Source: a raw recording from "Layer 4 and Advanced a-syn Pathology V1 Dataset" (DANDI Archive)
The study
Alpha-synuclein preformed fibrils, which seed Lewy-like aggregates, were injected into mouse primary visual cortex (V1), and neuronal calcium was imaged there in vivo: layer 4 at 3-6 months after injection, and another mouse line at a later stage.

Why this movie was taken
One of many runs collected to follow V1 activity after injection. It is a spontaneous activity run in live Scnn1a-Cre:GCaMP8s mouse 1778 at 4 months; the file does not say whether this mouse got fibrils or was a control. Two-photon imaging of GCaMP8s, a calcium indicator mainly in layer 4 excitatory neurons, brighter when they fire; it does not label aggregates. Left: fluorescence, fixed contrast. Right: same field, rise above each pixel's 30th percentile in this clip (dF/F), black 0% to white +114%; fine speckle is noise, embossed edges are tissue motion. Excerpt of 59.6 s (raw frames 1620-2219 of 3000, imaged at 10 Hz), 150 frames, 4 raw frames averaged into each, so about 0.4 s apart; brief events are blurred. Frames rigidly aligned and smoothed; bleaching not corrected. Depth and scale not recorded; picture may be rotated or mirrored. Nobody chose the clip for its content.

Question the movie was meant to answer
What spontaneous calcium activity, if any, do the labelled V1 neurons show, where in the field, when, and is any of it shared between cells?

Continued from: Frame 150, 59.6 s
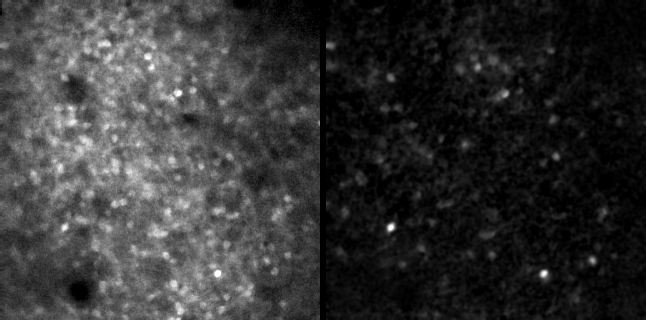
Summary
Layer 4 excitatory neurons in V1 receive thalamic input, excite one another and are restrained by inhibitory cells mostly unlabelled here. GCaMP8s brightens as calcium enters during spiking, so each rise is an indirect, slightly delayed record of firing.

Activity ran on two levels. Strong firing was sparse and rotated among cells. From about 4 to 12 s a few scattered neurons stayed raised for seconds, probably through repeated firing; one lower neuron lasted until about 20 s, and one vessel-side neuron was on from 21.6 to about 47 s with brief dips. Local groups overlapped at 19.2-21.6 s, near the upper vessel from 30.8 s, in the upper field at 43.6-44.8 and 49.2-52.8 s, and several scattered cells fired together briefly at 54.0 s. Under this, the whole labelled tissue rose and fell by up to 40% of its median, with lulls at 15.6-16.0, 25.2-27.2, 46.0-48.4 and 54.8-56.8 s, abrupt recoveries at 27.6, 48.8 and 57.2 s, and a peak at 36.0 s. Most of these swings came with little or no tissue movement and unchanged fine structure, so they are probably shared neuropil activity rather than motion. A change in light level cannot be excluded in one channel.

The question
Largely answered for single cells. Labelled neurons clearly show spontaneous calcium activity: compact somata rise and fall individually across much of the field. Some activity is shared. Locally, it is best seen in the column of cells near the upper vessel from 30.8 s and the groups at 19.2-21.6 and 43.6-44.8 s. Across the field, the number of bright spots standing out from their surroundings went from one to four in the deepest lulls to over 40 near 35-36 s, more than chance overlap would give, and followed the neuropil. That count is partly inflated, because weak cells scale with overall brightness. The cause, such as arousal, was not recorded. Real displacement of about three to five pixels affects 20.4-23.6 and 50.4-53.2 s, so weak changes there are less certain. Onsets are resolved only to about 0.4 s, stray light may mix, and the 30th-percentile baseline could hide constant activity. Nothing here addresses fibril effects.

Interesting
1. The field-wide lulls end in one 0.4 s step of 16 to 25% and fall more gradually. This could be a switching network state seen in the neuropil, which in layer 2/3 of V1 is far more coherent than cell bodies [PMC5519560]. Confidence is moderate; raw 10 Hz frames with pupil, running, field potential and a laser monitor would decide.

2. Three cells, one in the upper central region and two in the central-lower field, flared together at 23.2 and again at 52.4-53.2 s. They may be a repeatedly recruited group, but both times the brain was moving. The soma near the largest vessel at 0.0 s is also the one active at 57.6-59.6 s. Analyse all 3000 frames against time-shuffled traces, excluding moving periods.

3. Touching neurons sometimes start together but stop separately, as after 30.8 s, yet over the clip close neighbours were on average hardly more correlated than distant cells. Common input reaching scattered cells, with different inhibition or excitability, would fit; chance is possible. Faster imaging with neuropil correction, plus single-cell optogenetic stimulation, would test coupling.

4. Some neurons hold high calcium for seconds while neighbours stay low. This could mean sustained firing or slow calcium clearance in particular cells. Cell-attached recording during imaging would separate them.

